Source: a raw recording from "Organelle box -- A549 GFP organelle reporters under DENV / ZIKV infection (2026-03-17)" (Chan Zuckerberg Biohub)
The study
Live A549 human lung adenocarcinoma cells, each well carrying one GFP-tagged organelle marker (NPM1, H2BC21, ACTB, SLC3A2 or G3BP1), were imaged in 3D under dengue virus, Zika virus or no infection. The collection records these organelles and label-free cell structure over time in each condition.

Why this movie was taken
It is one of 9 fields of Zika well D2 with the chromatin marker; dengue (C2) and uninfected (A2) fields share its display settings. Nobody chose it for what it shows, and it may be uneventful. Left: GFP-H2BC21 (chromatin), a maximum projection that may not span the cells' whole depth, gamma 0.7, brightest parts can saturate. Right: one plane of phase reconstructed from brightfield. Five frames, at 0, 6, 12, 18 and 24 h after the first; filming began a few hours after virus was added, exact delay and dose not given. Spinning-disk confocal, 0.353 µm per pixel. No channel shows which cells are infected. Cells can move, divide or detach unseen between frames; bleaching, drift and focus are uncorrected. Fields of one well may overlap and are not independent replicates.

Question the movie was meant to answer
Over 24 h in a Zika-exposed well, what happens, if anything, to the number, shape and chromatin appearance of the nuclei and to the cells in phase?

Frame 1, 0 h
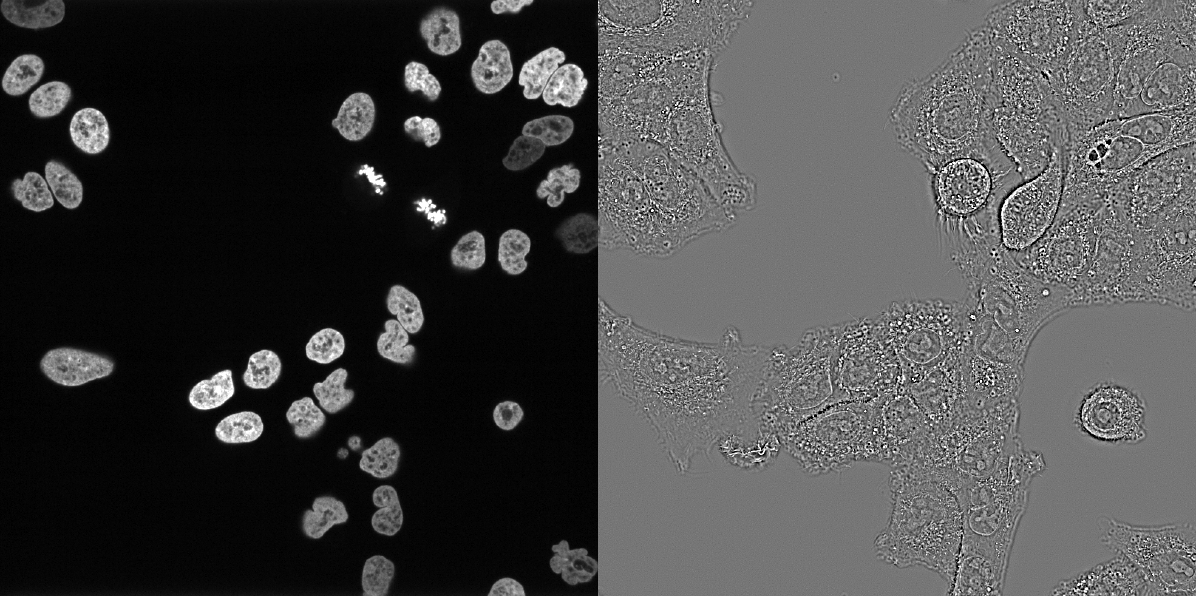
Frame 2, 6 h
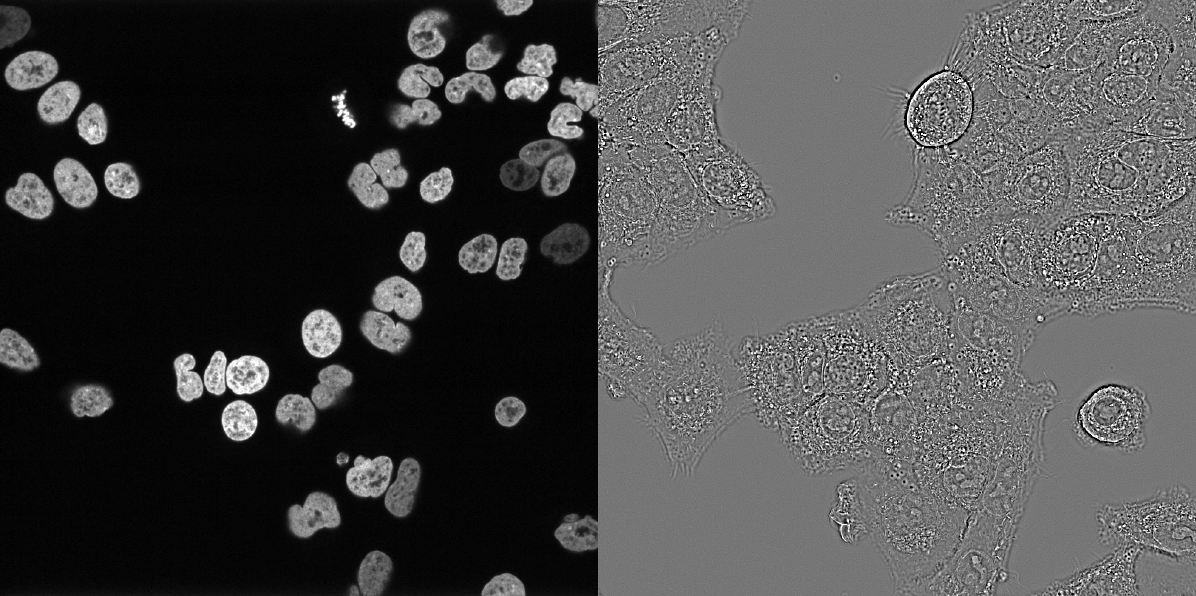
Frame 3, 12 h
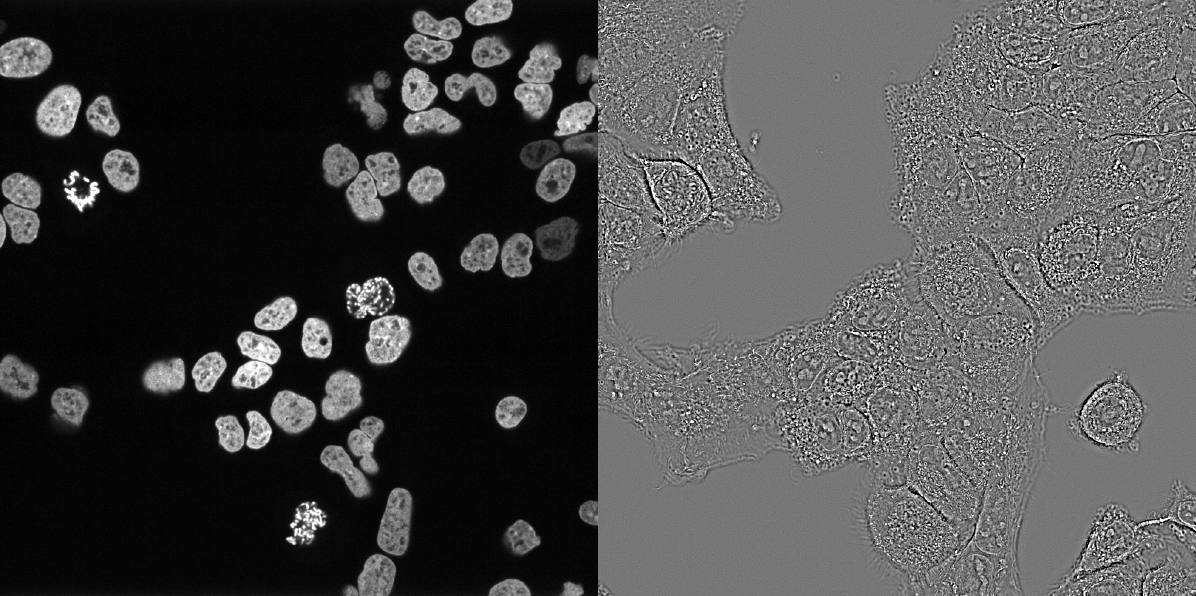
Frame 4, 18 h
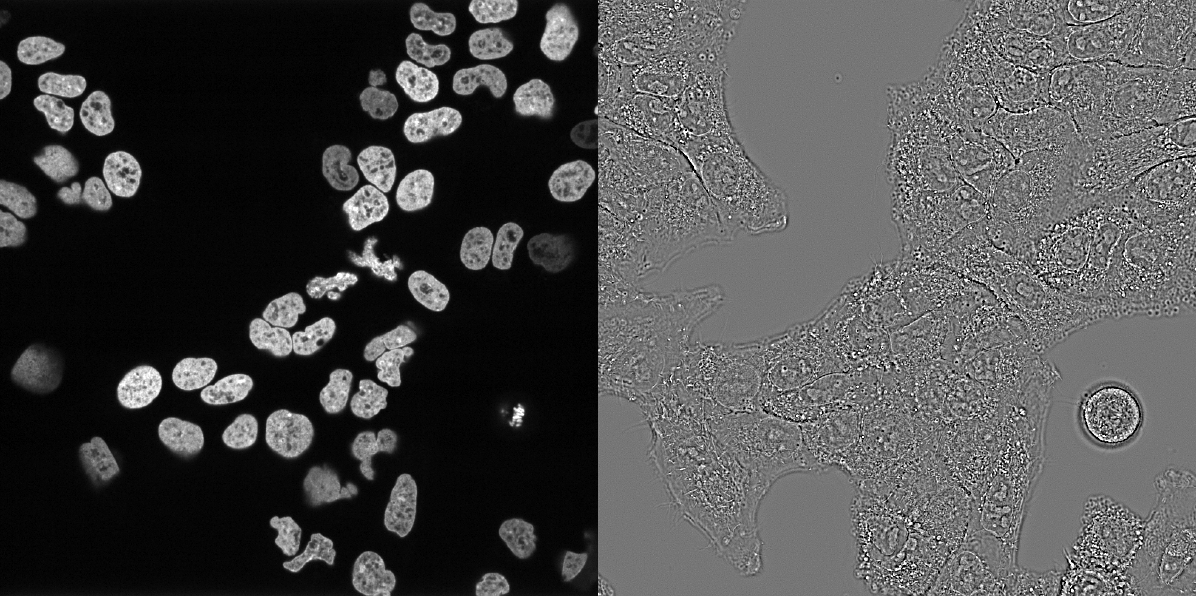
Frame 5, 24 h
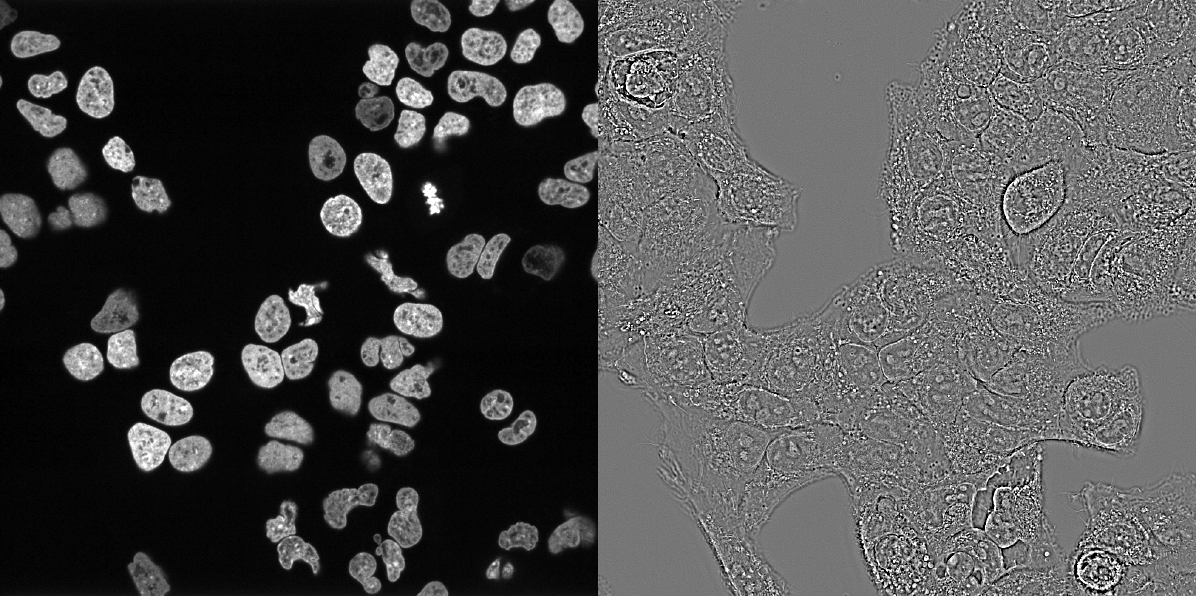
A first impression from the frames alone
Two crumpled chromatin masses persist for at least 6 h in flat cells, with pointed ends that seem to face each other. Seen: at 18 h two dense, jagged histone masses lie where a prophase nucleus stood at 12 h. At 24 h they have moved apart but still lack a smooth outline or nucleolar holes, and both carry drawn-out tails. A tip of the left mass points roughly toward the right mass at both times. Established: normal daughters round up and decondense within an hour or two, and a chromatin bridge can stretch and distort both sister nuclei as the cells migrate apart. Inference: these may be sisters deformed by a thin unresolved or broken bridge, or nuclei whose envelope reassembled poorly. The notes favour poor reassembly; a bridge would explain the tails and their near-equal histone signal. No bridge is visible and parentage is only moderately sure. A viral link is untested.

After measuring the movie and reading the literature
One crumpled pair of nuclei outlasts cell division
In one field from a Zika-exposed well, a cell preparing to divide at 12 hours was replaced by two crumpled nuclei that were still misshapen at 18 and 24 hours, with no visible DNA thread across the wide gap between them at 24 hours; the cause, and any role of the virus, is unknown.

What cannot be settled comes first: nothing here marks the nuclear envelope or infection, frames are 6 h apart, and only one uninfected division could be followed. Cause and viral link are untested.

What is seen: a dividing cell normally rebuilds two smooth, swelling nuclei within an hour or two (established knowledge). Here a lobed prophase nucleus at 12 h is gone at 18 h, and two ragged chromatin masses lie there. At 24 h they have moved apart but are still misshapen. Such a persistent ragged pair followed 1 of about 16 divisions I could assign by eye in the main movie and five others. The masses are sisters with about 80% likelihood, from place and timing; their histone totals are near-equal but also typical of the field, so weak evidence.

Several measurements trim the first reading. The masses are only moderately compact, with area about 70-80% of median and signal far below mitotic. The right mass is among the least convex objects (0.5th and 1.3rd percentile), but the left is only at the 6th percentile at 18 h, matched by nuclei of a distorted pair in a dengue field. The left tip points at its partner, but the right mass's sharpest tail at 24 h points away.

The bridge idea was tested at 24 h. Across the 15.5 µm gap no path avoiding other nuclei rises above background; a thread at about 2% of nuclear brightness should have shown, one at 1% might not. At 18 h blur prevents a verdict. Nuclei on intact bridges reportedly stretch into ovals along the bridge, unlike these branched shapes, but an earlier, histone-poor or out-of-depth bridge remains possible.

The first reader missed a second 12 h division in this field that gave a misshapen pair. Its nuclei are smoother, and its parent was already bean-shaped, which suits inherited lobing as much as faulty rebuilding. I put rebuilding or expansion failure at 40%, ordinary lobing or squeezing 28%, a bridge 20%, early death or slippage 10%. Projection can exaggerate folds and hide threads but is unlikely to create both ragged nuclei twice.

Other Zika-well divisions were mostly ordinary or lumpy, and lobed or ragged single nuclei also occur uninfected. The record reports none of this. The nearest paper opened counts mitotic errors in Zika-infected neural progenitors; left as new is only the description of one crumpled A549 pair. An NS4A-ANKLE2 route is conceivable, but ANKLE2-knockout cells showed no relevant nuclear-area or mitotic-count change. Five-minute imaging with lamin and infection markers would decide.

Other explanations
(1) Ordinary A549 lobing or squeezing in crowded flat cells, exaggerated by projection: 28%. For: lobed nuclei in all conditions including uninfected; lobed parents; left mass at 18 h only at the 6th percentile. Against: raggedness and missing holes exceed what I saw elsewhere.

(2) Chromatin bridge, intact or broken: 20%. For: paired distortion, one tail aimed at the partner, masses separating. Against: no thread at 24 h at about 2% of nuclear intensity, the sharpest right-hand tail points away, branched rather than stretched shapes; published intact-bridge nuclei are oval along the bridge and deform less after breakage. Not excluded: a bridge at 18 h, histone-poor, outside the projected depth, across other nuclei, or broken earlier.

(3) Early dying cells or mitotic slippage: 10%. Against: ordinary signal, no fragmentation, no rounding in phase.

(4) Imaging artefact alone: 2%. Neighbours in the same frames are sharp and smooth. Projection can exaggerate folds or overlap and hide a thread, but is unlikely to make both nuclei ragged at two times.

A viral contribution to (1)-(3) or to the leading reading is untested.

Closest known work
NEAREST, PMC5180086 (opened, passages): H2B-labelled Zika-infected human neural progenitors, imaged every 10 min, at least 500 mitoses per condition; laggards, micronuclei, multipolar divisions and progeny death exceed mock. Same: abnormal mitotic outcome in live histone images under Zika. Differs: cell type, counts and controls; passages read do not describe crumpled surviving sister pairs. Left as new: only the description of one such A549 pair.

PMC11379398 (opened, passages): Ankle2 or BAF depletion in fly cells gives misshapen or fragmented, hypercondensed nuclei; for Ankle2, fragmentation arises after mitosis. Differs: fly cells, no virus.

PMC11103583 (opened, passages): review; ANKLE2 loss gives abnormal nuclei, and Zika NS4A binds ANKLE2. Possible link only.

PMC11796389 (opened, passages): ANKLE2-knockout Huh7 cells show no relevant nuclear-area change and no mitotic-count difference with or without Zika. Weakly against a large effect.

PMC12528419 (opened, passages): nuclei on intact chromatin bridges stretch along the bridge; deformation falls after breakage. Differs: oval shape, no virus.

PMC10766649 (opened, passages): Zika gathers ER and cytoskeleton around nuclei; no matching nuclear phenotype in passages read.

PMC13258145 (opened; searched words matched only a reference). PMC6548778, PMC6468536, PMC7354628, PMC2851613: abstract openings only.

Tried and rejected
Low-solidity counts: below 0.75, 8 objects in the main field, 2 in DENV_2, 1 in each other Zika field, 0 uninfected. A post hoc cut of low solidity with high intensity gave 4 in the main field, 1 in ZIKV_4, 1 in uninfected1_6, 0 in the other three. Rejected as evidence of a viral effect: lists include mitoses, touching pairs and defocused objects, cut-offs were chosen after looking, fields are not independent and the movie was preselected.

Parent and daughter histone totals (629 against a daughter sum of about 960): rejected for DNA content; projection and saturation.

Automated daughter measurement: several pairs merged or matched the wrong object (distances over 10 px), so those rows are not used; division outcomes were scored by eye.

First segmentation merged neighbours; replaced in a check. Straight-line thread profiles were contaminated by other nuclei and blur; replaced by best path with injected threads. My earlier claim that 1% threads would stand out was too generous: that value lies within background.

